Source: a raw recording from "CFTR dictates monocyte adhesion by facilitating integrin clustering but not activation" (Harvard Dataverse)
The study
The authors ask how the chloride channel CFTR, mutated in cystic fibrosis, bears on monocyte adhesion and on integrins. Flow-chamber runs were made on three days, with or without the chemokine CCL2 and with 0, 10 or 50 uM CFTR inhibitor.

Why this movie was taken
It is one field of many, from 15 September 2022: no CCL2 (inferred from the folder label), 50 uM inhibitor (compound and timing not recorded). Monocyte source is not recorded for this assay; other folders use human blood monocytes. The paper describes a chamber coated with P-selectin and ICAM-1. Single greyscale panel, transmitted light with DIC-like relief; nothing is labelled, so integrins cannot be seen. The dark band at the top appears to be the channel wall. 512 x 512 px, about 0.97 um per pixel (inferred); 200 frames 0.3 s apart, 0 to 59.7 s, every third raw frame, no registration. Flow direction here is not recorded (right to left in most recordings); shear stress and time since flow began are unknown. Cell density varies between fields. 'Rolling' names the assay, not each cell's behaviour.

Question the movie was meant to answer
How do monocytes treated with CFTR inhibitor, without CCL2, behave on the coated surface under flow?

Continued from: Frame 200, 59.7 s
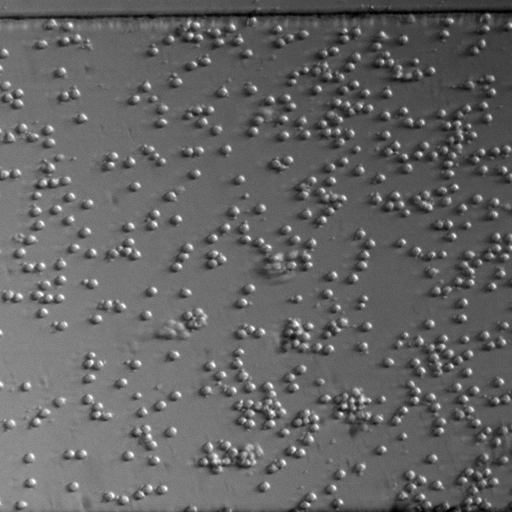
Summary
Monocytes are captured from flow, probably by P-selectin binding PSGL-1, and roll while those bonds form and break. Integrins binding ICAM-1 could arrest them, but neither molecule is visible. From 0.0 to 43 s single cells roll near 1 µm/s, and about a quarter stay put over any few seconds. About 5% of the starting cells never move.

Near 43 s the whole field changes. Mean rolling speed rises from about 1.1 to 1.8 µm/s, the share barely moving halves, and streaks of unattached cells lengthen. Flow probably rose, although none is recorded. The cells roll faster rather than detach: the count climbs throughout, from about 380 to 470.

Clumps repeatedly stall, release, jump tens of micrometres and are recaptured by resting cells (6.3-7.2, 21.9-22.5 and 29.7-30.3 s). The fastest jumps measured, near 270 µm/s, come after the speed-up (49.5-49.8 and 51.6-51.9 s). Drag probably breaks the few floor bonds of raised cells, and contact with settled cells restores load sharing; in neutrophils on P-selectin, one tether's failure makes the cell jump forward (PMC4928115). Some groups leave the field (33.6, 47.4, 55.8 s). No cell visibly spreads.

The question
Partly answered. With inhibitor and no CCL2, most monocytes roll, a minority hold, and clumps cycle between holding and release. Two untreated fields from the same day show the same rolling and clump cycling. One of them also speeds up, near 20 s, so whole recordings cannot be compared.

Over 48-60 s, median speed is 1.6 µm/s here, 1.9 and 2.9 in two other 50 µM fields, and 1.9 and 2.3 untreated. Minute-long holding is 5% here, 2% and under 1% in the other treated fields, and 7% and 1% untreated. The ranges overlap, so no inhibitor effect is visible without CCL2, but a few fields from one day cannot exclude one. Integrin state was not measured. P-selectin with ICAM-1 can partly activate β2 integrins in neutrophils without chemokine (PMC9692129), so a few arrested cells are expected.

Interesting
1. The speed-up sorts the holding cells. Of those holding for 6 s, about a third roll afterward, against under a fifth in earlier windows, while the 5% that never move stay through it. Some may be integrin-held and the rest selectin-held; sticky patches are an alternative. Some fixed cells carry particles, but so do rolling cells. Test with β2-integrin or ICAM-1 blockade and stepped, recorded shear.

2. Resting monocytes brake arriving clumps, yet the same pair was passed by one group (58.8 s) and slowed the next (59.7 s). The number of floor contacts may decide the outcome. The braking is clear; the mechanism is probable. Test by blocking L-selectin or PSGL-1, diluting the cells, and imaging contacts by interference reflection or TIRF.

3. Strings fold and rows turn over, with trailing cells moving to the front (18.9, 42.3, 43.8 s). This suggests cell-cell bonds acting as hinges under drag, which could distort average rolling speeds. The folding is clear; the hinge is a guess. Test by tracking single and clumped cells separately at several shear stresses and faster frame rates.

